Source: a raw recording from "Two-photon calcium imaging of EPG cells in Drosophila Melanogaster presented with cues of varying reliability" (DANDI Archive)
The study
The authors image EPG neurons, the head-direction (compass) cells of the Drosophila central complex, in head-fixed flies walking on an air-supported ball. They ask how cue reliability shapes the head-direction signal and how cues are combined and learned.

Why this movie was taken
It is one of many recordings, not chosen for what it shows. Adult female fly 50 (60D05/GCaMP7f; brighter when calcium rises), early in a session, before any conflict between cues. Closed loop: the cue moves with the fly's turns. Bright stripe alone until 19.8 s, then wind alone. The ball record shows turns in both directions until about 45 s, then a constant heading until about 57 s. Two-photon view of the protocerebral bridge, which runs across the frame; each half maps the full circle of directions. Top: fluorescence. Bottom: rise above each pixel's 20th percentile in this clip, more smoothed; leftover brain movement also shows there. 183 frames, about 0.33 s apart, 0 to 59.47 s. Each averages 3 volumes and all 12 planes, so depth is lost. Rigid in-plane motion correction; fixed contrast; rotated 90 degrees, possibly mirrored. Scale not recorded.

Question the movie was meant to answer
Where is EPG activity along the bridge over time, and how does it relate to the fly's turning and to the change of cue?

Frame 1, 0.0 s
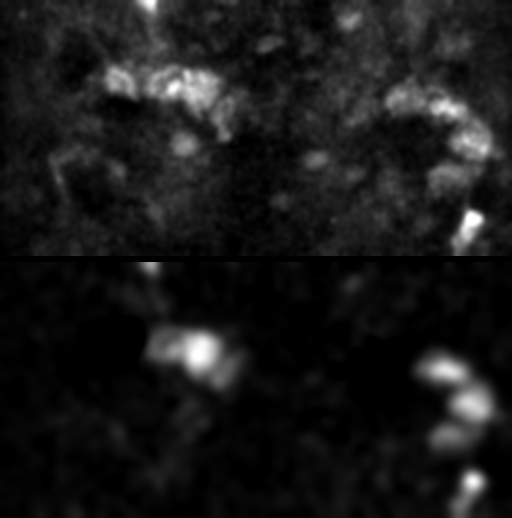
EPG neurons carry the fly's compass. Each takes input in one wedge of the ellipsoid body and sends an axon to a glomerulus of the protocerebral bridge, where GCaMP7f reports its calcium here. Other work shows that local excitation and broad inhibition, partly through Δ7 neurons in the bridge, confine activity to one bump on the ring, which appears as one bump in each bridge half. PEN neurons shift it as the fly turns, while ring neurons carrying visual and wind signals anchor it to the world. The experiment asks whether the bump keeps following heading when wind replaces the stripe.

With the stripe on, the compass already holds a localized heading estimate. In one half, calcium peaks in one glomerulus toward the midline, with weaker neighbours; in the other, it is raised in about three adjacent glomeruli along the outer curve. An inner peak paired with an outer one fits two copies of the circle running in the same order rather than mirrored. Some glomeruli beside the bumps fluoresce but show little rise, so they are probably near their quiet level. The bright structures at the frame edges lie off the bridge and may be EPG neurites or cell bodies. One frame cannot show whether the bump is moving.

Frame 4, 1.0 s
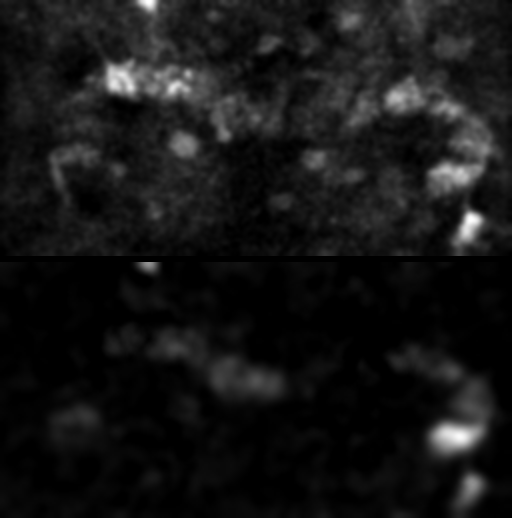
The compass bump has shifted, which suggests the heading estimate is rotating while the stripe is on. In the half where calcium peaked near the midline, that glomerulus fades within about a third of a second, and weak activity builds over the rest of the second in the next glomeruli inward. In the other half, calcium drains from the upper outer curve and becomes concentrated in the glomerulus at the lateral end. Both bumps thus step the same way along the bridge, supporting two copies of the circle in the same order. A faint rise at the first half's own lateral tip fits the bump starting to wrap around.

A turn probably drives PEN neurons to push the bump on, though no turn is visible here. The fading glomeruli probably combine reduced EPG firing with slower GCaMP7f decay. The first half's dimness could mean weaker calcium or simply less sensor in its medial glomeruli.

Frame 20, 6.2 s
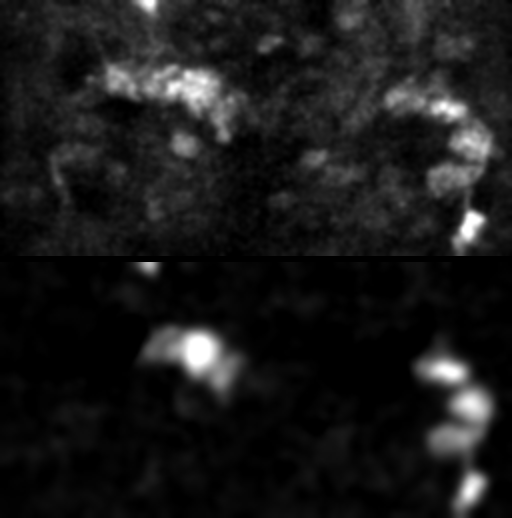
The compass returns to one heading for about four seconds despite two brief lapses, then swings back the way it came. Until 5.2 s, EPG calcium is mostly in the second half's lateral-end glomerulus, with weak activity in the first half's innermost glomeruli and lateral tip. Around 2.3 s and again at about 4 s that peak weakens while faint calcium spreads along both halves; each time the same site recovers within a second. The ball record, after a 45° turn by 1.5 s, changes only 4° up to 4.5 s. The lapses therefore need no turn, and the steady stripe probably helps the recurrent circuit restore its site.

Within the next second, both bumps step back along the bridge in the same direction. The first half's bump flares in the glomerulus just lateral to the dim medial ones, while its lateral tip fades, as wrap-around predicts. The second half's bump climbs the outer curve, leaving residual calcium at the lateral end, probably partly slow GCaMP7f decay. The record shows a 74° turn opposite to the first between 4.5 and 6.0 s, so the bump is following the fly, probably through PEN neurons. Stronger PEN drive during turning may add to the flare. The first half's earlier dimness now looks specific to its medial glomeruli, favouring less sensor there.

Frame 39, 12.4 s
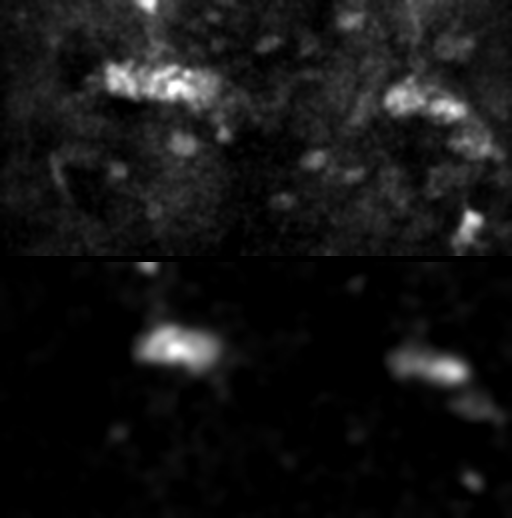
The compass bump settles, steps once more the same way, then holds a new heading at lower amplitude. By 7.2 s the second half's lateral-end glomerulus has drained, which supports the earlier reading of residual calcium and slow GCaMP7f decay. The bump then stays put until about 8.2 s.

Over the next second, both bumps move again. The first half's peak spreads laterally, away from the midline, while the second half's outer-curve glomerulus weakens and its more medial neighbour gains calcium. This matched step fits a small further turn in the direction of the previous swing, again probably driven by PEN input.

From about 10 s the position barely changes, while peak calcium sags slowly. The stripe is still on, so losing the cue cannot explain this. Slower walking or turning may reduce excitatory drive, as bump amplitude falls with less movement in other recordings; sharing activity across neighbouring glomeruli may also lower the peak. The bright structure below the lateral end dims more slowly than that glomerulus, so it may be a neurite or cell body of EPGs serving that region.

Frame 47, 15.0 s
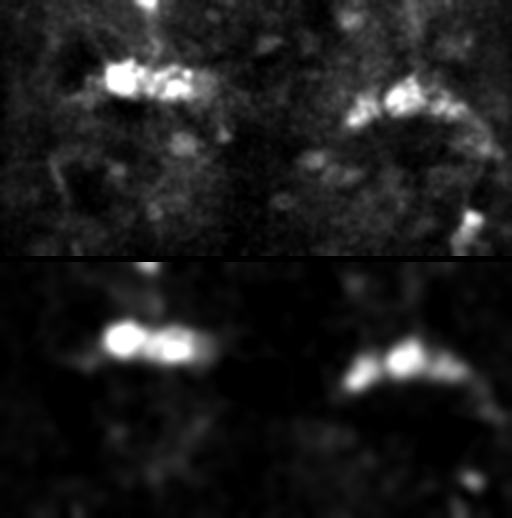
The compass leans slightly one way, then reverses into a larger, faster shift, and calcium rises with each movement. Until 13.4 s both bumps hold their low-amplitude position. At 13.7–14.1 s EPG calcium strengthens on the midline side of the first half's bump and in the second half's lateral outer curve, a lean of only about 10°. At 14.7 s it is returning, and within the next third of a second it floods a more lateral glomerulus in the first half and two more medial ones in the second, a shift of about 55°. That first-half glomerulus had fluoresced with little rise, so it was indeed near its quiet level.

The large shift fits the ball record, which is steady to 13.5 s and then turns 35° by 15.0 s in the sense that moved the bump this way before; PEN neurons probably drive it. The small lean has no recorded net turn and could be a brief movement between samples. Recovery of amplitude under the same stripe supports reduced movement as the cause of the earlier sag. Weaker trailing activity probably includes slow GCaMP7f decay.

The structure below the lateral end dimmed while the outer-curve glomerulus next to the lateral end brightened, and the lateral-end glomerulus itself stayed quiet. It is therefore an uncertain guide to activity there.

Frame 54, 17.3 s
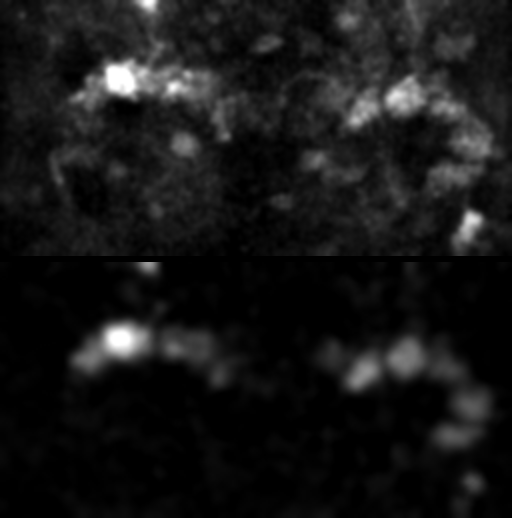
The compass fails to follow a large turn although the stripe is on, then loses amplitude and sharpness. The ball record turns back by 74° between 15.0 and 16.5 s, a change that earlier would have carried the bump as far toward the first half's midline. Both bumps instead keep their strong position until 15.7 s. By 16.3 s EPG calcium has leaned only about 30° that way, toward the midline in the first half and laterally in the second, and at 16.7 s it is heading back. The heading estimate has therefore slipped relative to the world.

From 17.0 s the peaks weaken while normally quiet glomeruli gain calcium: the first half's lateral and innermost ones, and the second half's medial and lateral-end ones. The first half keeps one clear peak, but the second becomes nearly flat. The lateral end fills while the bump moves away, so slow GCaMP7f decay cannot explain it. This weak second site lies near where the turn should have placed the bump, so stripe-driven ring neurons may be exciting the correct site while recurrent excitation still holds the old one. Weaker inhibition, partly through Δ7 neurons, could also permit the spread. The stripe is still on, so cue loss is not the cause.

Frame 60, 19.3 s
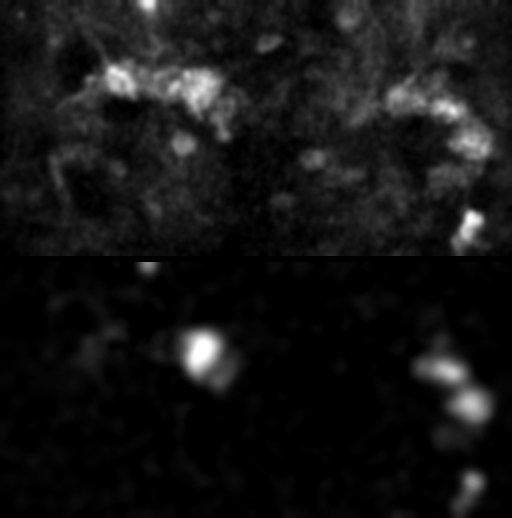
The compass relocates by a large step just before the stripe goes off, so cue loss cannot be the cause. Until 18.3 s the bump drifts about one glomerulus laterally in the first half and medially in the second as calcium sags, although the ball record keeps turning the other way until 18.0 s. From 18.6 s EPG calcium builds near the first half's midline and along the second half's outer curve while the old peaks persist. By 19.0 s the first half carries two similar peaks with weaker activity between; a third of a second later only the new site is strong in each half.

The step spans about a third of the circle, toward the first half's midline. The recorded turn around it is only about 50° and in the sense that had moved the bump laterally, so a simple turn cannot account for it. Two sites sharing activity, then one prevailing, instead suggest a jump. The new site is also within about 10° of where the relation between bump and heading seen before 15 s would place it. Stripe-driven ring neurons have therefore probably pulled the slipped compass back into register. The old site's abrupt loss and the sharp new bump suggest that broad inhibition silences the loser, with slow GCaMP7f decay adding to the overlap.

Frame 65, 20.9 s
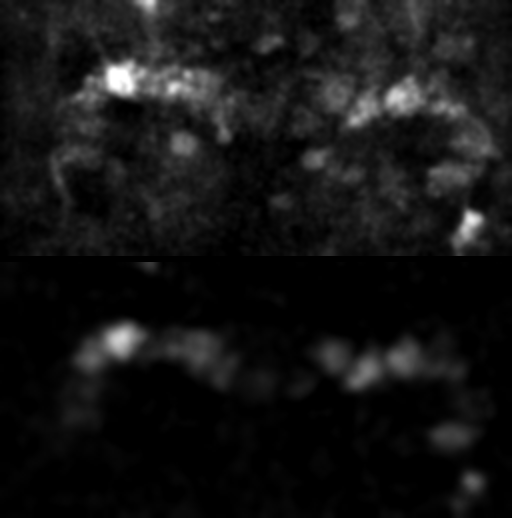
The compass bump breaks up as wind replaces the stripe, then begins to re-form elsewhere. EPG calcium still holds its sharp position at 19.9 s, so the heading estimate survives the first moment of the switch. A third of a second later that peak has collapsed and weak calcium spans much of both bridge halves. Innermost glomeruli and the second half's lateral end gain calcium, so slow GCaMP7f decay explains the fading old site but not this spread.

By 20.9 s a more lateral glomerulus leads in the first half, and medial ones lead in the second as its outer curve drains. The new bump, broader and weaker, is about 100° away. The ball record changes by only 6° between 19.5 and 21.0 s, so a net turn does not explain the relocation. Removing visual ring-neuron input and adding wind input probably destabilised the stripe-matched site and let another win through recurrent competition. The winner is near the site the compass held just before the 19 s jump, which suggests a return to a state the circuit had recently favoured. The compass also slipped under the stripe from about 16 s, so one switch cannot prove that the cue change caused this slip.

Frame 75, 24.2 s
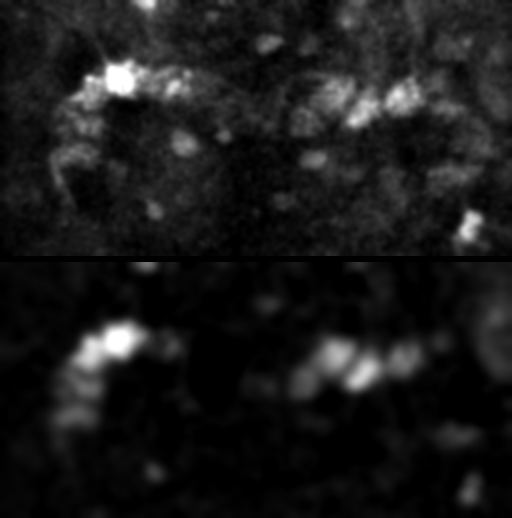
The compass consolidates a single bump under wind alone but does not follow the fly's next large turn. The medial glomeruli of the first half and the outer curve of the second empty by 21.9 s, so the broad activity at the switch was a transition. Slow GCaMP7f decay probably sets part of this clearing, while broad inhibition silences the losing site. At 21.9 s EPG calcium leans further toward the lateral tip in the first half and toward the midline in the second; it returns by about 23 s.

The position then barely changes while the peaks strengthen by more than half between 22.9 and 24.2 s. The ball record turns 62° between 22.5 and 24.0 s, a turn that under the stripe would have moved the bump by about as much. Movement drive may therefore be raising EPG firing while PEN input fails to shift the bump, or another input holds it in place. A stable bump here is not an accurate compass: the offset from heading is changing. Recurrent activity can hold the position without any anchor, and in darkness the bump is known to drift from heading (PMC5440168). Structures brightening off the bridge mean brain movement may add to the apparent rise.

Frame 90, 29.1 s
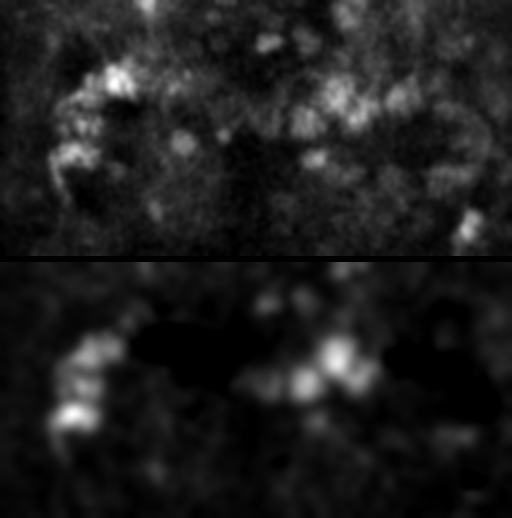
Under wind alone, the compass keeps its place through a further large turn, then wavers between two neighbouring positions. The ball record turns another 68° between 24.0 and 25.5 s, yet the leading EPG glomeruli hardly change, so the bump has again failed to follow. Calcium along the bridge falls by about a fifth from 24.2 to 27.4 s, with a brief partial recovery at 26.8 s. Wind has therefore not raised bump amplitude lastingly, and fluctuating walking could explain the sag.

From 27.1 s the first half's upper bend and its lateral-tip neighbours take turns leading, while the second half's weight shifts by about one glomerulus in step. The upper bend surges at 28.4 s, and by 29.1 s the tip leads. Each swing covers roughly 30°, but the record changes by only 3° from 27.0 to 28.5 s. Short turns back and forth between samples could drive this through PEN neurons; noise moving a loosely anchored bump could do so too.

The second half's lateral end brightens with the tip-leading frames at 28.1 and 28.8 s and weakens when the upper bend leads at 28.4 s. This fits wrap-around, because the first half's tip and the second half's far end lie next to each other on the ring.

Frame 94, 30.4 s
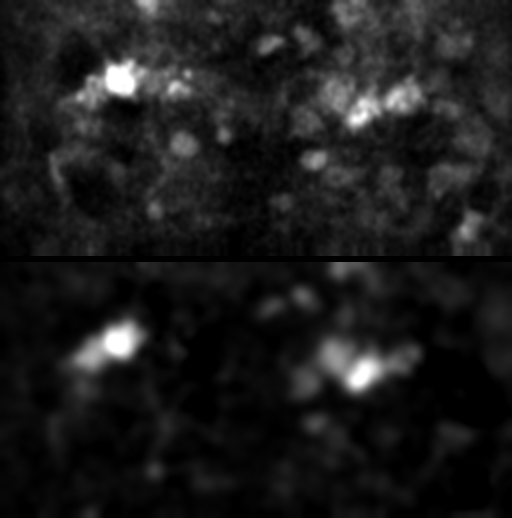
The compass reverses, swinging about 45° back toward the position it held before the tip took over, and concentrates into a narrower bump under unchanged wind. It does this in two phases. From 29.1 to 29.7 s EPG calcium mainly drains from the far side of each broad bump: the first half's lateral tip, then the second half's most medial active glomeruli.

Within the next third of a second, calcium surges in the first half's upper-bend glomerulus and the second half's peak moves one glomerulus laterally. By 30.4 s both new peaks hold or strengthen, and the first half's tip is nearly quiet. The total rise along the bridge is slightly lower than at 29.1 s, so activity is redistributed rather than increased. The upper bend also rests about four times brighter than the tip, so its larger rise may partly reflect more sensor.

The ball record changes by only 10° between 28.5 and 30.0 s, in the sense that would move the bump this way. A brief larger turn acting through PEN neurons is possible, but the step exceeds the recorded change; noise or a pull from wind input could add to it. The old side weakens before the new side surges, suggesting that lost local drive starts the change and inhibition then sharpens it.

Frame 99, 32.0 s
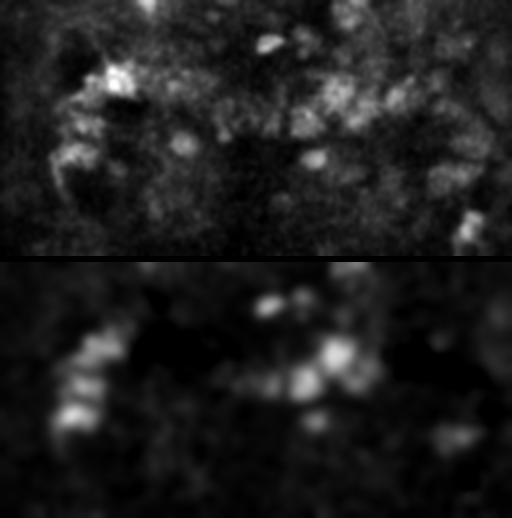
The compass holds its sharp position for about a second, then steps again toward the position it reached at 29.1 s, with a broader bump. EPG calcium stays concentrated in the first half's upper bend until 31.4 s, though the lateral tip begins to rise faintly from 31.0 s. By 31.7 s the tip has strengthened sharply while the upper bend gives way; by 32.0 s the tip leads. The second half's peak moves medially in step, with weaker activity reaching the midline.

The ball record turns 25° between 30.0 and 31.5 s in the sense that moved the bump this way under the stripe, so PEN drive is a plausible cause, although the bump moves about twice as far. The new side gains before the old one collapses, the reverse of the previous swing's order, so neither order is a fixed rule. Slow GCaMP7f decay may widen the bump. The upper bend's peak falls, but the total rise along the bridge is about the same or slightly higher, so calcium has spread rather than weakened.

The second half's lateral end brightens again as the bump nears the wrap point, which supports wrap-around. A turn could explain this step, but its excess size leaves room for a loosely held bump that moves between favoured positions.

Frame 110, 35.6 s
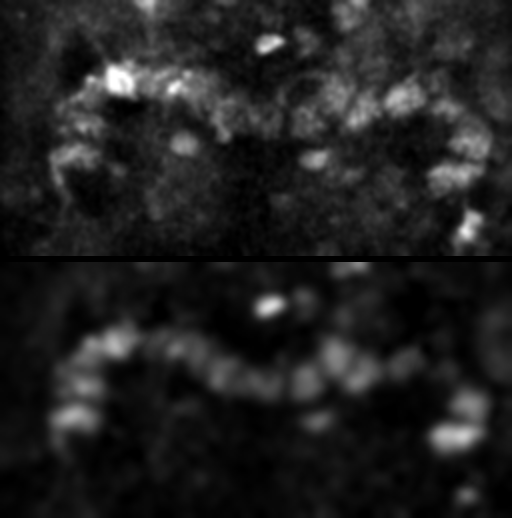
The compass wavers between its two neighbouring positions, then EPG calcium spreads across almost the whole bridge and a second site appears. From 32.0 to 35.0 s the first half's lead alternates between the lateral tip and the upper bend, and the second half's weight moves back and forth by about one glomerulus. The ball record turns 47° between 33.0 and 34.5 s, which should have carried the bump toward the first half's midline; no such lasting shift appears.

By 35.3 s the bump leans toward the tip again. Within the next third of a second the second half's lateral end surges to become its peak, and in the first half weak calcium extends to the midline while the tip stays bright. The record turns 84° the other way between 34.5 and 36.0 s. That turn should carry the bump past the first half's tip and across the wrap point, to just these places: the second half's lateral end and the first half's midline. PEN neurons may therefore be driving a rapid shift while the old site persists, with slow GCaMP7f decay adding to the overlap. The outer curve gains little because the wrap route need not cross it.

Wind is unchanged, so such broad activity does not need a cue switch; this weakens the cue-loss explanation for the breakup at 20 s.

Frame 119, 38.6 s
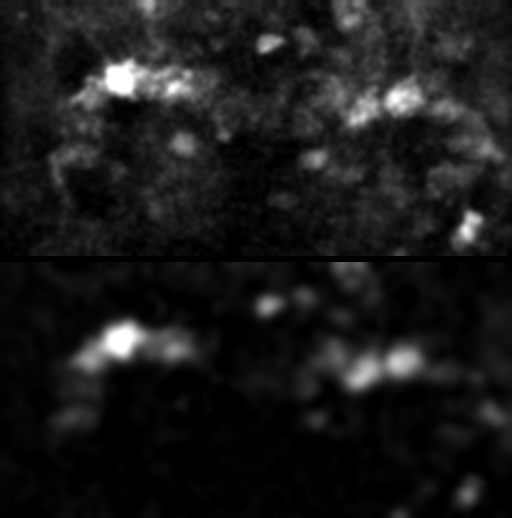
The compass suppresses the activity that had spread along the bridge, falters once more, then settles into a sharp bump close to its earlier position. By 36.6 s EPG calcium is again concentrated in the first half's upper bend and in the second half's medial glomeruli, while the second half's lateral end has weakened. By 37.3 s that lateral end partly recovers, and by 37.9 s both halves hold weak, spread activity. By 38.6 s calcium surges in the upper bend and its medial neighbour, and in two paired glomeruli of the second half, where the lead has moved one glomerulus laterally. The lateral end is nearly quiet.

The ball record reads the same at 36.0 and 37.5 s, so no net turn brought the bump back to its old site after the spread at 35.6 s. The compass has therefore failed to keep the preceding 84° turn. The lateral end's fall, return and loss as the main site strengthens fit competition resolved by inhibition, probably involving Δ7 neurons; unresolved turns out and back remain possible. The final shift toward the first half's midline agrees in direction with a recorded 33° turn from 37.5 to 39.0 s, which PEN neurons may have relayed while renewed movement strengthened the bump. Wind stays constant, so it alone does not set the bump's sharpness.

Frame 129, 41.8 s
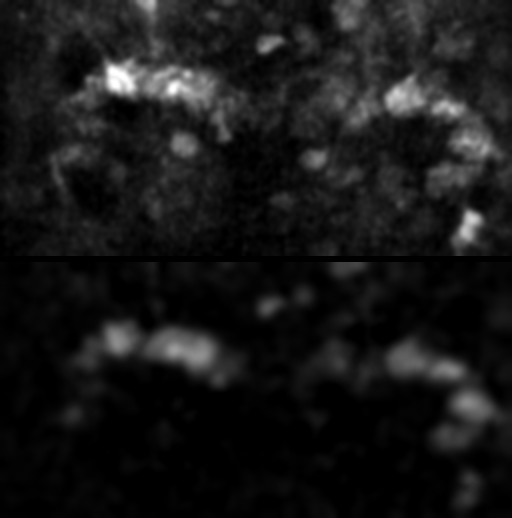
The compass holds its sharp position for about a second, loses focus, then moves toward a new position as a broad, weak bump, opposite to the way the fly turned. Until 39.5 s the first half's upper bend still leads while EPG calcium falls. By 40.2 s activity is leaning medially there and laterally along the second half's outer curve. This agrees in direction with a recorded turn of 25° between 39.0 and 40.5 s, probably relayed by PEN neurons.

At 40.5–40.8 s calcium spans most of both halves. The first half's lateral tip and the second half's medial glomeruli gain signal although the bump is leaving that side, so slow GCaMP7f decay cannot explain all of this spread. The ball record turns 90° the other way between 40.5 and 42.0 s, and these are the glomeruli that turn should favour. The response does not last, and the old site partly recovers at 41.2 s.

By 41.8 s the upper bend has yielded to its medial neighbours, and the second half's activity reaches toward the lateral end as its medial glomeruli empty. The outer curve fills continuously, so the bump looks swept rather than jumped, but against the recorded net turn. Noise or competition in the recurrent circuit is therefore more likely than PEN drive, unless brief turns fell between samples. Wind is unchanged.

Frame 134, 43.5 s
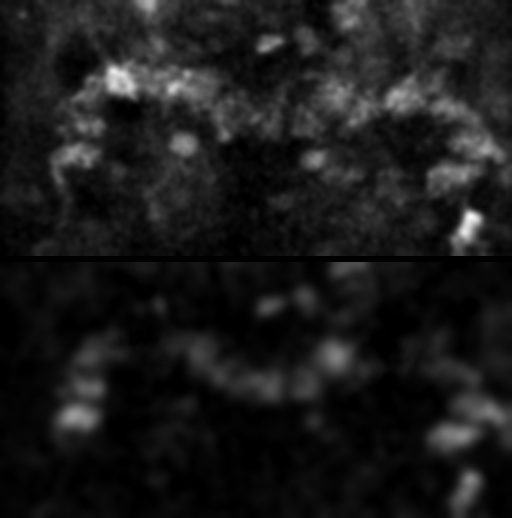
The compass first sharpens its new position, then relocates by roughly a third of the circle under unchanged wind. By 42.8 s EPG calcium is concentrated medial to the first half's nearly silent upper bend and along the second half's outer curve, completing the previous shift. At 43.1 s the upper bend and the second half's medial glomeruli partly recover, a small reversal.

A third of a second later the main peaks collapse. The first half's lateral tip surges alongside weaker activity reaching the midline, while the second half gains a medial peak and keeps activity at its lateral end. On the ring these sites adjoin, so this is probably one broad bump straddling the wrap point, the clearest support yet for wrap-around.

The ball record turns 32° between 42.0 and 43.5 s, in the sense that moves the bump toward the first half's midline and then across the wrap point. The direction fits, but the bump moves several times further than the recorded turn. PEN drive may have started the movement, but a slip or jump of the recurrent network seems needed for the rest, unless a larger turn and return fell between samples. The old peak's rapid loss suggests inhibition helps silence it and GCaMP7f decay is not always limiting.

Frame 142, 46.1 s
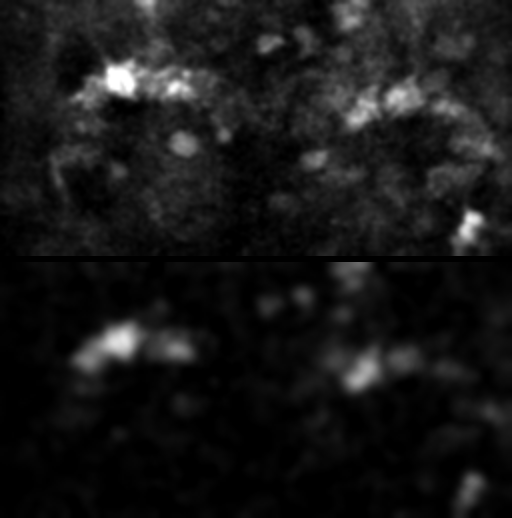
The compass wavers around the wrap point for about 1.6 s, then gathers into a sharp bump at its earlier position without a recorded turn. By 43.8 s EPG calcium strengthens in the first half's medial glomeruli and the second half's lateral end. By 44.8 s it leans back toward the 42.8 s site, so the relocation at 43.5 s was unsettled. At 45.1 s the first half's lateral tip recovers and the lean reverses.

Within 0.6 s the upper bend surges and the second half's peak moves to its medial glomeruli as the lateral end empties. By 46.1 s both peaks are sharper and the wrap region nearly silent. The bump has moved by over a third of the circle, yet the ball record changes by only 3° from 43.5 to 45.0 s and is the same at 46.5 s. A net turn therefore cannot be the cause. Weak activity between tip and upper bend just beforehand allows a rapid sweep, but the recurrent circuit probably settled into a site it had favoured since 21 s, with broad inhibition clearing the rest. Wind input might bias it toward that site.

Calcium stays high for a second or more after recorded turning stops, so turning alone does not set amplitude; forward walking or the settling of competition might contribute, as may slow GCaMP7f decay.

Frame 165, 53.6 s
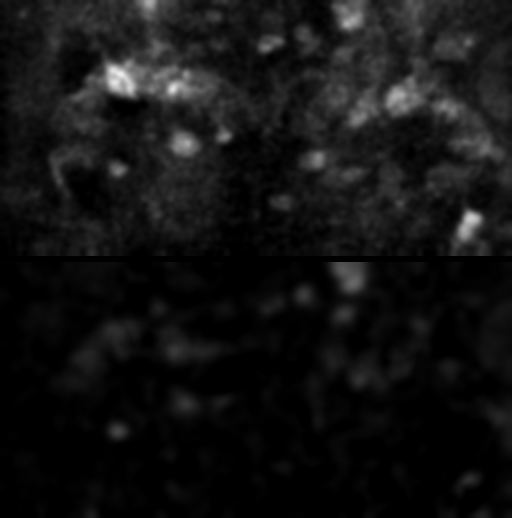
The compass loses most of its amplitude and wanders, although the ball record shows a constant heading. By 47.4 s EPG calcium has fallen in the first half's upper bend, while the second half's lateral end holds a weak patch. By 48.7 s the first half is almost flat. At 49.7 s a weak bump appears medial to the upper bend, matched along the second half's outer curve. By 51.0 s the upper bend leads again and strengthens to 52.3 s, but by 53.6 s only faint, scattered activity remains; the total rise along the bridge is about a third of its 46.1 s level.

The fly has probably stopped walking, removing movement drive. Elsewhere, EPG bump amplitude varies with turning speed, and the bump weakens when PEN output is blocked (PMC5440168). Other flies filmed in this way also faded while their heading was constant. A weak bump with uncertain anchoring could then drift through noise in the recurrent circuit. The matched pair at 49.7 s argues against brain movement alone, though small off-bridge spots brighten.

Wind therefore neither sustains nor firmly pins the bump here. Because the bump moves while the fly does not turn, a matched shift in both halves is no proof of a turn. The strong calcium at 46.1 s was probably a transient left from the last movement.

